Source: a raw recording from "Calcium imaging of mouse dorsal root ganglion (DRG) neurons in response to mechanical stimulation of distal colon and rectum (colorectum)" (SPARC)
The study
The collection was made to characterise how sensory neurons serving the distal colon and rectum (colorectum) respond to chemical stimuli, and to map them across thoracolumbar and lumbosacral DRGs. Mechanical stimuli (distension, mucosal shear) were given first. Colorectum, spinal nerves and DRGs were kept connected ex vivo in 32–34°C Krebs solution.

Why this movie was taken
It is one recording of many, not chosen for what it shows. It films the L1 DRG of mouse 20200924 (saline group; sex and age not given) during graded colorectal distension, 15 to 60 mmHg according to the caption; the stimulus is read from the file name. VGLUT2 neurons express GCaMP6f (brighter when calcium rises); only a small share of a ganglion's neurons serve the colon. Left: widefield fluorescence, reduced in size. Right: same field, aligned, showing local rise over baseline relative to surroundings (black none, white 6%), lightly smoothed. The right panel hides whole-field changes; focus shifts, movement or debris can light it up, and rings or crescents when tissue shifts are probably dust. 175 frames, one in 7 of 1225, so brief events can be missed. Frame times, stimulus onsets and scale are unknown; complete recordings of this series last about 30–35 s.

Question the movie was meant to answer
Do any neurons in this ganglion change their calcium signal during colorectal distension, and if so where and when?

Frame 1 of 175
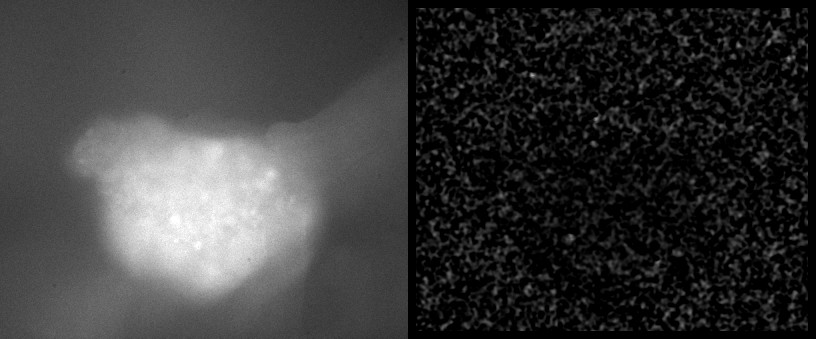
The L1 dorsal root ganglion holds the cell bodies of sensory neurons, each sending one axon branch out to the periphery and another to the spinal cord. A minority of L1 neurons reach the colon, through the lumbar splanchnic nerve (PMC6288476); their endings lie in its wall, where stretch is thought to open mechanically gated channels and trigger spikes. When spikes reach the soma, voltage-gated calcium channels open and GCaMP6f in the VGLUT2 neurons brightens, then fades over a second or so as calcium is cleared. Because gut, nerves and ganglion remain connected, graded distension asks which somata are driven by stretch, and at what pressure some join in.

At this moment the ganglion looks essentially at rest. The packed somata give a broad resting glow, with a few brighter cell bodies that probably carry more indicator or higher resting calcium, or lie nearer the surface; brightness alone does not show firing. The rise-over-baseline map is almost all fine noise, dimmer over the ganglion, where stronger fluorescence makes the relative noise smaller. One spot in the lower half of the ganglion is faintly raised, but similar spots are lit outside the ganglion, where there are no cell bodies, so it is more likely noise or dust than a neuron with raised calcium.

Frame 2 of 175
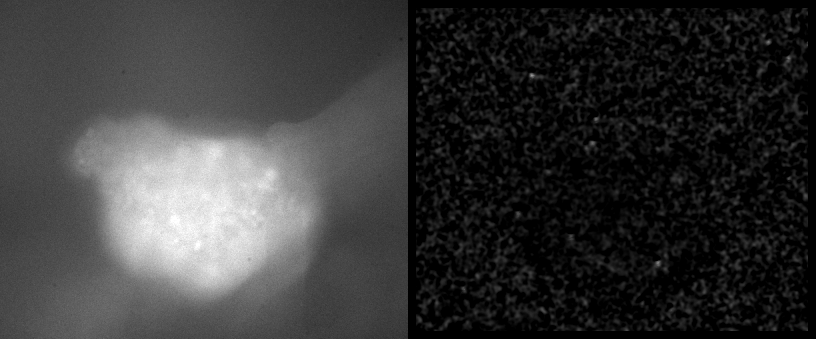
The ganglion stays at rest over this interval: no soma shows a calcium rise that stands clear of the noise, and the brighter cell bodies keep the same pattern and resting glow. Either no colonic afferent here is being driven yet, or any firing is too sparse to lift GCaMP6f in the soma detectably. With the stimulus onset unknown, this does not tell us whether the gut is still undistended.

The faintly raised spot in the lower half of the ganglion has weakened rather than grown, so it gives no sign of a neuron becoming active. A few sharper points now stand out, but they are smaller than a soma. Several lie next to dark specks in the fluorescence view, including some outside the ganglion where there are no neuronal cell bodies, so they are probably dust rather than neurons firing. The tissue itself has not measurably moved between these two frames.

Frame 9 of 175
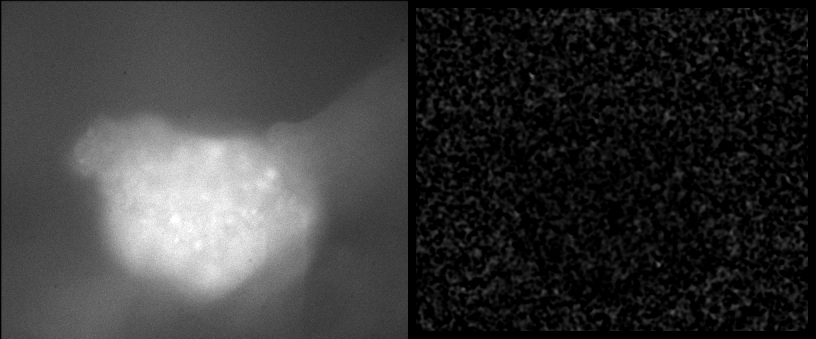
The ganglion's neurons remain at rest: across this interval, roughly a second or slightly more if the recording has the usual length, no cell body shows a sustained calcium rise. The brighter somata keep their places and resting glow, and the map over the ganglion stays at noise level. One bright soma near the side where the nerve joins carries a trace of raised signal that flickers within the noise, so it cannot be called active.

The points smaller than a soma persist for several frames, then weaken together, both inside and outside the ganglion, and at the end of the interval the whole ganglion starts to move away from its starting position. Shared timing on and off the tissue supports dust rather than firing. Because gut, nerve and ganglion are in continuity, the movement could be the first pull of a distending colon, but a drift or bath movement could start the same way.

Any colonic afferents in view are therefore either not yet driven or firing too little to fill the soma with detectable calcium. Without the pressure trace, this quiet cannot be firmly assigned to the undistended gut.

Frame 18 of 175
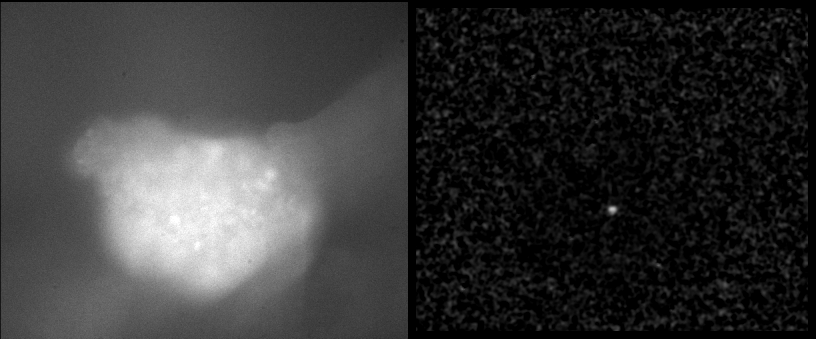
One neuron near the middle of the ganglion has begun a calcium response, the first convincing one in this recording. Its soma is at noise level through frame 13, first rises at 14–15, is clearly raised by 17 and brighter still at 18. If the recording has the usual length, that climb takes nearly a second so far. The signal grows in one place, is compact and soma-sized, and has no matching change elsewhere, so calcium entry explains it better than dust or a tissue shift.

A rise sustained over several frames suggests a burst of spikes, with calcium entering the soma faster than it is cleared. The increase is only about 3% over baseline, partly because out-of-focus glow from neighbours dilutes it, and is barely visible in the raw fluorescence.

The other somata stay quiet, so this is not a ganglion-wide event. The whole ganglion began shifting at about frame 9, roughly a second before the rise, and now holds a new position about a quarter of a soma's width away. If the shift is the pull of the first distension, the neuron may be a low-threshold colonic afferent; without the pressure trace, spontaneous firing remains possible.

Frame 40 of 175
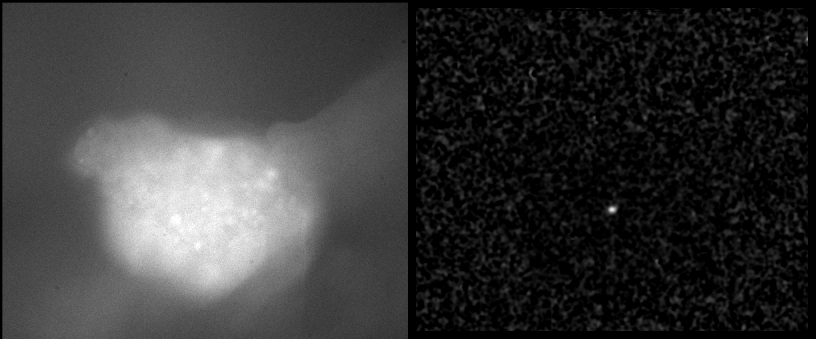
The same central neuron keeps its calcium high across this whole interval, about 4 s if the recording has the usual length. Its soma strengthens to a peak of a little over 4% above baseline at frames 23–27, then sags slowly, to about four fifths of the peak by frame 40. After a single brief burst, GCaMP6f would be expected to fade well within this time, so the neuron is probably still firing, with calcium entry nearly balancing clearance. Slow calcium release from mitochondria could also prolong the signal.

The ganglion holds its shifted position until about frame 31, moves most of the way back, and shifts again at frame 40, further than before. If these movements follow colonic distension and release, the neuron's calcium outlasts the first distension without a step down. That would suit after-discharge or slow clearance, but a stretch afferent would be expected to quieten on release, so it weakens the link to distension and leaves spontaneous discharge open.

No second soma joins in with a lasting rise, consistent with sparse colonic supply: in lumbosacral ganglia only about 3% of VGLUT2-lineage neurons were traced from the colorectum (PMC6513768). The small transient points and the crescent at frame 40 look like dust.

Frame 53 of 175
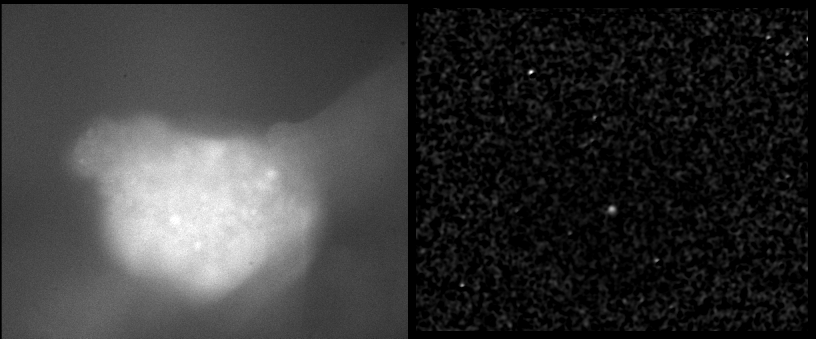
The central neuron is still active, but its calcium is slowly falling. Its soma stands clear of the noise throughout, yet weakens by about a fifth from frame 40 to 53, over about 2–2.5 s if the recording has the usual length. After an abrupt stop in firing, GCaMP6f would probably fade faster, so spikes are likely continuing at a lower rate, although slow calcium clearance could look the same.

The ganglion meanwhile completes its second shift, to about half a soma's width from its starting place, and holds there. If this marks a second, stronger distension, the neuron is not driven harder by it: its calcium keeps declining through the onset. That would require an ending already adapting or saturated, or a cell that is not following colonic stretch at all.

The bright soma near the nerve side, noted earlier for flickering, shows a faint soma-sized rise around frame 42 that then sinks toward the noise. This could be a brief spike burst, but dust points appear across the field at the same moment, so displacement of a bright cell is equally plausible. No second neuron is convincingly recruited.

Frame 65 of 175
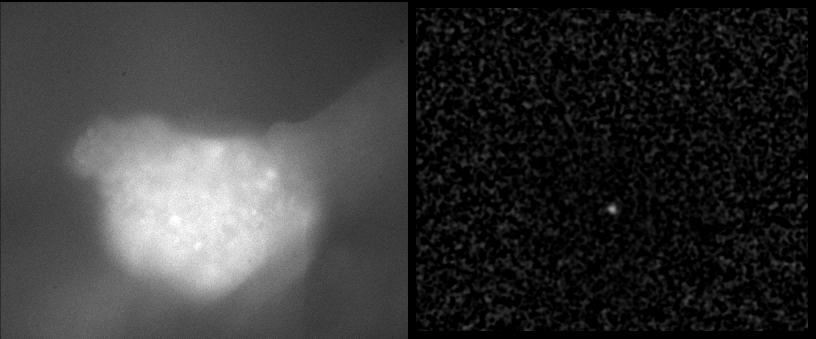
The central neuron is still holding its calcium above baseline, and the decline noted up to frame 53 has levelled off. Its soma dips by about a third at frames 57–58, then returns by 60–62 to about its level at 53. The tissue stays still during this dip, so it is probably a brief lull in firing followed by more spikes, although noise contributes to its exact size.

The soma has now been raised for roughly 8–10 s if the recording has the usual length. Without a return to baseline, continued firing at a reduced rate remains likelier than simple clearance after a stop, although slow calcium release from internal stores could contribute.

At frames 64–65 the ganglion moves most of the way back toward its starting place and the dust points vanish, while the soma stays raised. That argues against tissue movement as the cause of its signal. If the return marks release of the colon, the neuron has not yet quietened in response. No other neuron joins in, so there is no sign of higher-threshold afferents being recruited.

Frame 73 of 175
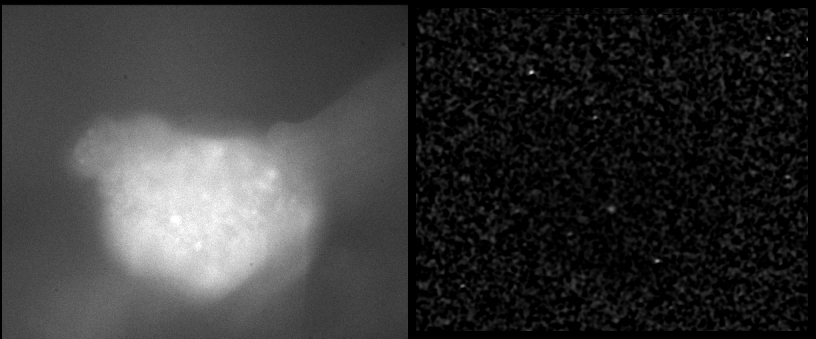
The central neuron gradually loses calcium over this interval. Its soma begins to weaken at frame 66–67, recovers slightly around 69, and by frames 73 holds only about 60% of its frame 65 level, still clearly above the noise. If the recording has the usual length, the fall takes about one and a half seconds, a pace that would suit spikes slowing while pumps and exchangers clear the calcium, rather than an abrupt stop.

The decline comes while the ganglion rests in its returned position. If that position means the colon has been released, less drive from stretch would explain it; the neuron's own slow rundown would look the same, since it was already declining before. At frames 72–73 the ganglion shifts again, further than the previous two times, and dust points light up inside and outside it. The fall precedes this shift, so movement does not explain it.

The cell recovered from a similar dip around frames 57–58, so this may be another lull rather than the end of its response. No other soma joins in.

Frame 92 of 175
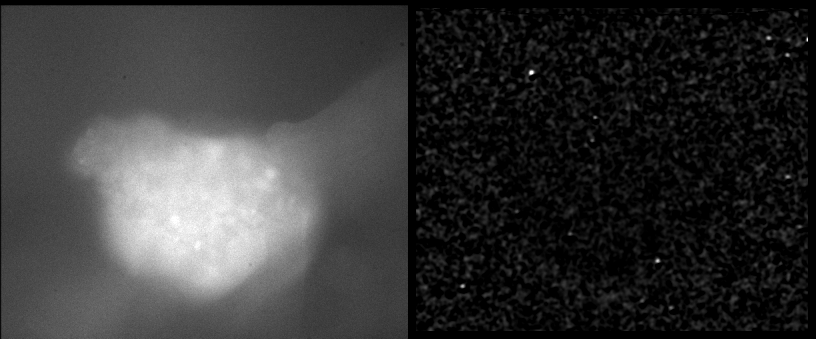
The central neuron recovers partly, then loses most of its remaining calcium. Its soma climbs by more than half from frame 74 to a crest at 80, falls back at 82–83, is clear again at 85, and then declines to a faint trace at 92. The alternation probably reflects intermittent spike bursts as firing fails, but it is too sparsely sampled to establish a rhythm. The decline from frame 86 to 92 takes a little over a second if the recording has the usual length, which suits pumps and exchangers clearing calcium once spikes stop or become very sparse.

The ganglion holds its third shifted position, about three quarters of a soma's width from its starting place, and the dust points stay lit. Movement therefore explains this fall poorly. If the shift marks a third distension, the small recovery just after it could be a weak response to stretch, and the later loss would happen while stretch is still held, as in an adapting ending. The recovery is no larger than the fluctuations that occur without any shift, so this link is tentative.

No other soma shows a lasting rise, so no new afferents are visibly recruited.

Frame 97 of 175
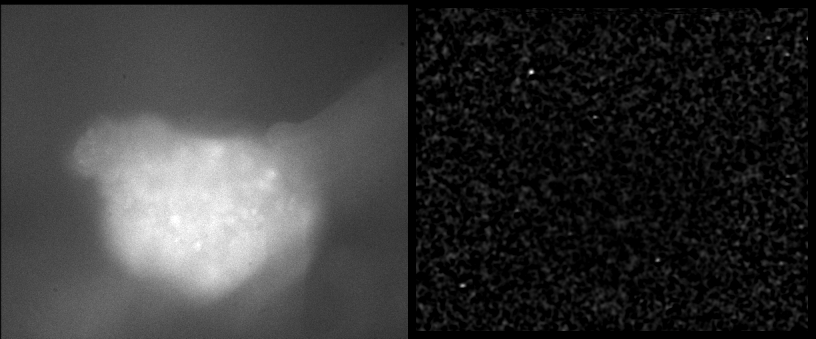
The central neuron finishes losing its calcium rise. Its soma still carries a faint trace at frames 92–93 and reaches baseline within the noise at 95–97, the first time since its response began. This slow tail suits clearance of the last calcium after spikes have stopped or become very sparse; single spikes could still be passing without lifting GCaMP6f detectably.

The ganglion holds its shifted position until frame 96, so the final loss is not produced by movement. The dust points fade at frame 97 as the tissue starts to ease back, and the soma does not brighten with them in that frame.

No other neuron is recruited. If the shifted position means that the colon is still stretched, this afferent fell silent during the stretch and no higher-threshold cell in view is detectably driven. Without a pressure trace, the end of a spontaneous discharge remains equally possible.

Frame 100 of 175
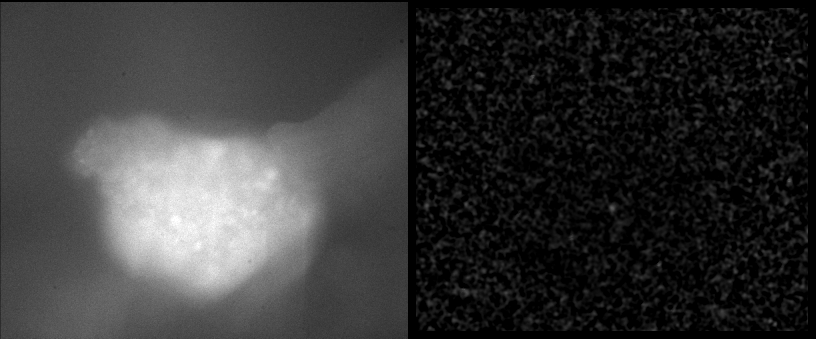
The central neuron is probably starting to take up calcium again. A faint, soma-sized rise appears at the same place near the middle of the ganglion, weak in frame 98 and slightly clearer at 99 and 100, about half a second if the recording has the usual length. It is far weaker than the early peak, so it probably reflects a few renewed spikes.

The rise begins as the ganglion moves most of the way back toward its starting place and the dust points fade. If this return marks release of the colon, the neuron is resuming activity as stretch ends, which would suit rebound firing, movement of the relaxing gut wall or spontaneous discharge better than a simple response to held stretch. Because the two changes coincide within a frame or two, a small contribution from the cell moving back into better view cannot be excluded. It is unlikely to be the whole cause, because the same soma was clearly visible earlier in the shifted position. No other soma is visibly recruited.

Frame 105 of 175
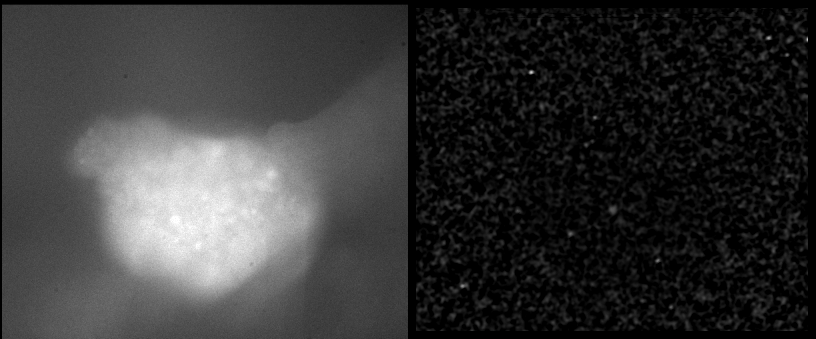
The central neuron now holds a weak but persistent calcium rise, so the faint signal at frame 100 looks like a real second response rather than noise. Its soma stays raised at the same place in every frame from 100 to 105, about a second if the recording has the usual length. It grows at most slightly, remaining near a third of the early peak. This would fit low-rate firing, with small calcium entries nearly matched by clearance.

Through frames 101–104 the ganglion rests in its returned position and the dust is mostly quiet. If that position means the colon is not being distended, this firing occurs between stretches, which favours after-discharge or spontaneous activity over a direct stretch response. The soma remains raised at 105, when the tissue jumps again and sharp points reappear inside and outside the ganglion, so the shift does not create this signal.

The small spots elsewhere in the ganglion at 105 arrive with the jump and are probably dust, so no second neuron is convincingly recruited.

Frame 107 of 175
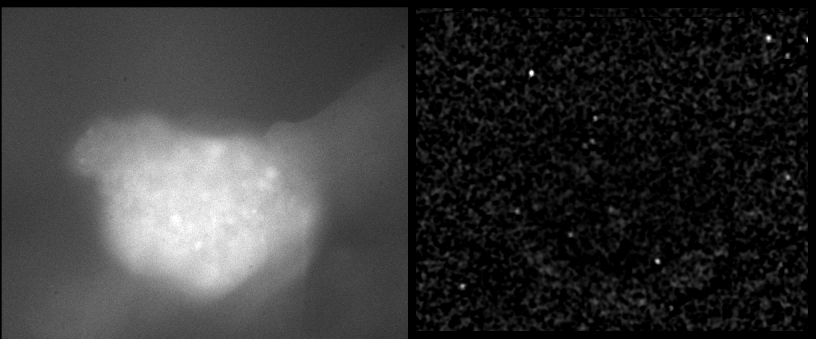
The central neuron keeps its weak second response as the ganglion makes its largest shift so far, to just over a soma's width from its starting place. Its soma is compact and raised at frame 105, slightly fainter at 106, and still about twice the noise at 107, about 0.4 s later if the recording has the usual length. The dip is small: it could be slightly fewer spikes or a brief effect of the movement itself. The bright cell bodies keep their sharpness, so the ganglion seems to slide sideways rather than leave focus.

Dust points brighten over the same frames, and a diffuse, patchy rise appears along the ganglion's lower edge and beyond it. This rise has no soma-sized source and crosses the tissue edge, so it marks movement and does not indicate a group of newly recruited afferents.

If the shift is the pull of a stronger distension, its onset brings neither an immediate jump in this neuron's calcium nor any other soma into play.

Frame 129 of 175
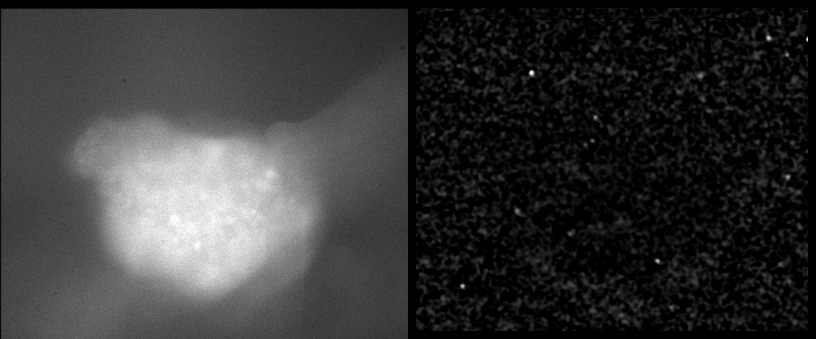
The central neuron briefly gains calcium, then loses it completely. Its soma climbs from frame 107 to a crest at 111, has halved by 114, fades through 117 and is indistinguishable from noise from about 119 to 129. If the recording has the usual length, the rise takes under a second, the loss about one and a half seconds and the quiet about 2 s. A short burst of spikes followed by calcium clearance would fit. The burst begins just after the ganglion's largest shift, so a brief, rapidly adapting response to a stronger stretch is possible, but irregular spontaneous firing would look the same.

The ganglion holds this shifted position through 129, the dust points and the diffuse rise along the lower edge persist, and the bright somata keep their sharpness. The soma was visible at 111 under the same conditions, so the later silence is a real fall in calcium. If the shift means that the colon is held at high pressure, this neuron has stopped responding to it.

No second neuron joins in. A small spot that strengthens slightly by 129 lies outside the ganglion, where no sensory cell bodies are expected, so it is probably debris.

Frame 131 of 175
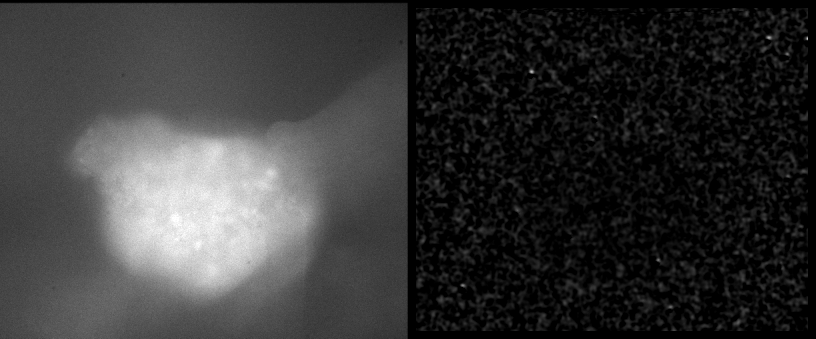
The central neuron stays at rest as the ganglion moves back toward its earlier position. Over about 0.4 s, if the recording has the usual length, the dust points fade together inside and outside the ganglion, and the diffuse patches along its lower edge sink into the noise. The central soma does not reappear as the tissue returns, so its silence since about frame 119 does not depend on where the ganglion lies. Calcium there has probably fallen close to baseline, with spikes stopped or too sparse to lift GCaMP6f. The cell did regain signal at the previous return, around frames 98–100, so a few more still frames are needed to be sure.

The fading of the diffuse rise together with the dust supports reading it as movement rather than recruited afferents. If the return marks release of the colon, the neuron fell silent about 2 s before it, while stretch was still held, so release did not cause the silence. No other neuron is visibly driven.

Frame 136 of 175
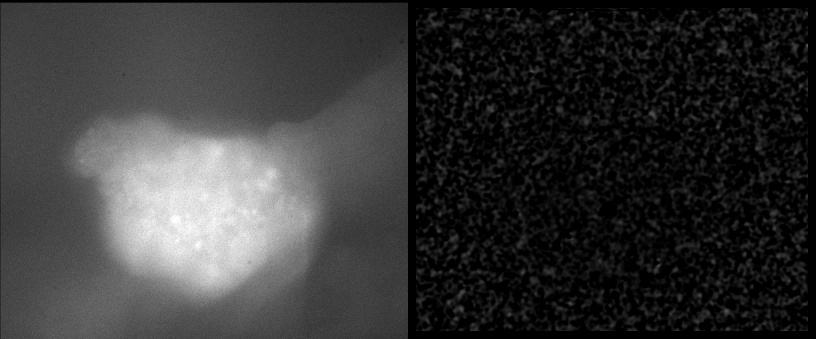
The central neuron stays at rest now that the ganglion is almost still, which makes a true return of calcium to baseline the best reading. The last dust points fade by about frame 133, the bright somata keep their places and sharpness, and the central soma remains within the noise through 136, about a second if the recording has the usual length. After its earlier silence, this cell regained a faint signal within a few frames of the dust settling. It does not do so here, so its spikes have probably stopped or become too sparse to lift GCaMP6f, and clearance has caught up. Very weak residual calcium would still be hidden.

No other soma rises in these clean frames, when a modest response would be easiest to see. Either the colon has been released, or any remaining pressure no longer detectably drives this afferent and recruits no other in view.

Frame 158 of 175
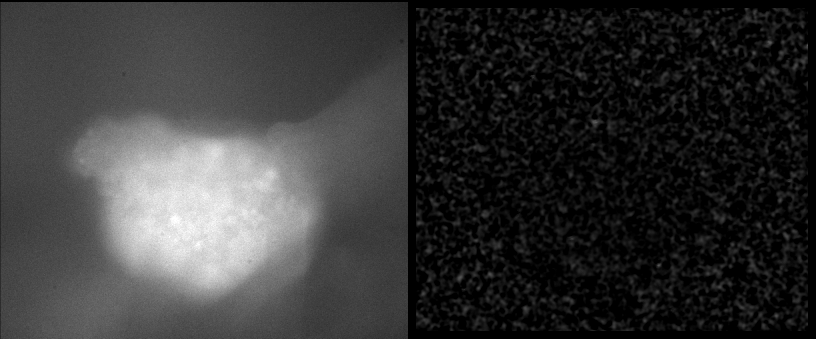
The central neuron stays at rest, and no other soma starts a calcium response. Its signal remains within the noise from frame 136 to 158, about 4 s if the recording has the usual length. Its detectable silence since about frame 119 now approaches 7–8 s, far longer than the half-second gap before its weak second response. The ganglion hardly moves in this stretch and the bright somata keep their sharpness, so movement or defocus is a poor explanation, although very weak signals could be missed.

The firing that sustained the earlier response has therefore probably stopped, or become too sparse for calcium to build up between spikes. The absence of any further large shift would fit a colon left undistended, and a stretch-sensitive afferent would then be expected to be quiet; a neuron whose spontaneous discharge has ended would look the same. The faint patch at frame 140 lies outside the packed somata and is gone by 143, so it is not a recruited neuron.

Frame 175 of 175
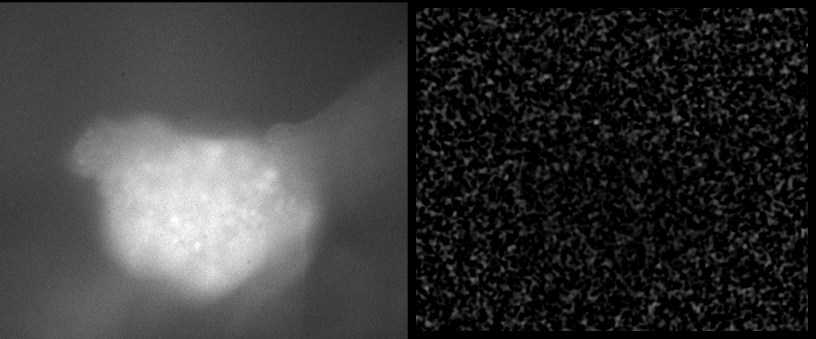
The ganglion ends the recording at rest. The central neuron shows no calcium rise over this last interval, about 3 s if the recording has the usual length, so it has now been detectably silent for roughly 10–11 s, since about frame 119. No other soma rises either. The stronger speckle at frame 175 covers the whole field, including areas without cell bodies, so it is noise rather than neurons firing together.

Across the movie, one neuron convincingly changes its calcium: it rises from frame 14, peaks at 23–27, declines unevenly to baseline by 95, and returns weakly at frames 98–118 with a crest at 111. Meanwhile the ganglion shifts four times, each time further, and returns in between, as it might if pulled by four distension steps. The neuron rises about a second after the first shift, but its calcium outlasts that shift, declines through the larger second one and is absent for most of the largest. A low-threshold afferent that adapts strongly is possible; a spontaneous discharge that happened to start early fits at least as well. Without the pressure trace, neither a threshold nor the cause of the final silence can be assigned. Deep or weakly firing afferents could have been missed.

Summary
Dorsal root ganglion neurons carry signals from the body to the spinal cord. In a colonic afferent, stretch of the gut wall is thought to open mechanically gated channels and trigger spikes. Spikes that reach the soma open calcium channels, so GCaMP6f brightens until pumps and exchangers clear the calcium.

Times assume a 30–35 s recording. The L1 ganglion starts at rest. One neuron near its middle begins to take up calcium at frame 14 (2.5–3 s) and peaks a little over 4% above baseline at frames 23–27 (4–5.5 s). It then declines unevenly, with partial recoveries, to baseline at frames 95–97 (16–19 s). A weaker rise returns at frame 98, crests at 111 (19–22 s) at about half the earlier peak, and is lost by about 119. From there to the end the neuron is detectably silent. No other soma shows a convincing, lasting response.

Meanwhile the whole ganglion shifts four times, at frames 9–31, 40–64, 73–97 and 105–129, each time further (from about a quarter of a soma's width to just over one), and moves most of the way back in between. Each shift lasts 4–5 s. Distension steps of 15, 30, 45 and 60 mmHg held for 5 s each were used in a published study with this kind of preparation (PMC6513768), so the shifts probably show the distending colon pulling on its nerves.

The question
The movie answers this partly. One neuron near the middle of the ganglion convincingly changes its calcium signal: it is at noise in frame 1, soma-sized and strong at frame 40, back in the noise at frame 97 and absent at frames 129 and 175. A weaker return is seen at frames 98–118. The points lit at frames 97 and 129 lie both inside and outside the ganglion and are probably dust.

Whether distension caused the response is not shown. If the four shifts mark the pressure steps, the neuron starts about a second after the first, but it does not quieten when that step ends, keeps declining through the larger second step, and is silent for most of the largest. A low-threshold, strongly adapting colonic afferent is possible, but so is spontaneous firing. Another distension recording of the same ganglion shows the same four shifts, yet a different neuron brightens there only after the last one, so slow calcium rises in this ganglion need not coincide with a step. No threshold can be assigned, and deep, brief or weak responders could have been missed.

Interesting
1. The neuron's calcium falls after an early peak although the ganglion is pulled further each time. This could mean adaptation, failing spike generation, or a cell unrelated to the colon. Splanchnic muscular afferents, whose cell bodies lie in thoracolumbar ganglia such as L1, adapt faster to held distension than pelvic ones (PMC6288476). I am confident of the decline, not its cause. Repeated distensions in random order, undistended controls and recording of the axon's spikes would test it.

2. The neuron shows a weak second response that begins as the ganglion moves back after the third shift and crests just after the fourth begins. It could be after-discharge, a response to movement of the gut wall, or irregular spontaneous firing. I am fairly sure it is real, because it persists through frames 98–113 with the tissue in both positions. Repeated trials and filming the colon with contractions blocked would separate these.

3. The ganglion's four growing shifts may serve as a built-in record of the distension steps. A T12 ganglion filmed in a probable distension recording shows similar growing steps, whereas an L6 ganglion filmed during mucosal shear shows none. I am fairly confident of this link, but position is not pressure, and gut contraction could add to it. Recording pressure together with ganglion position would test it.

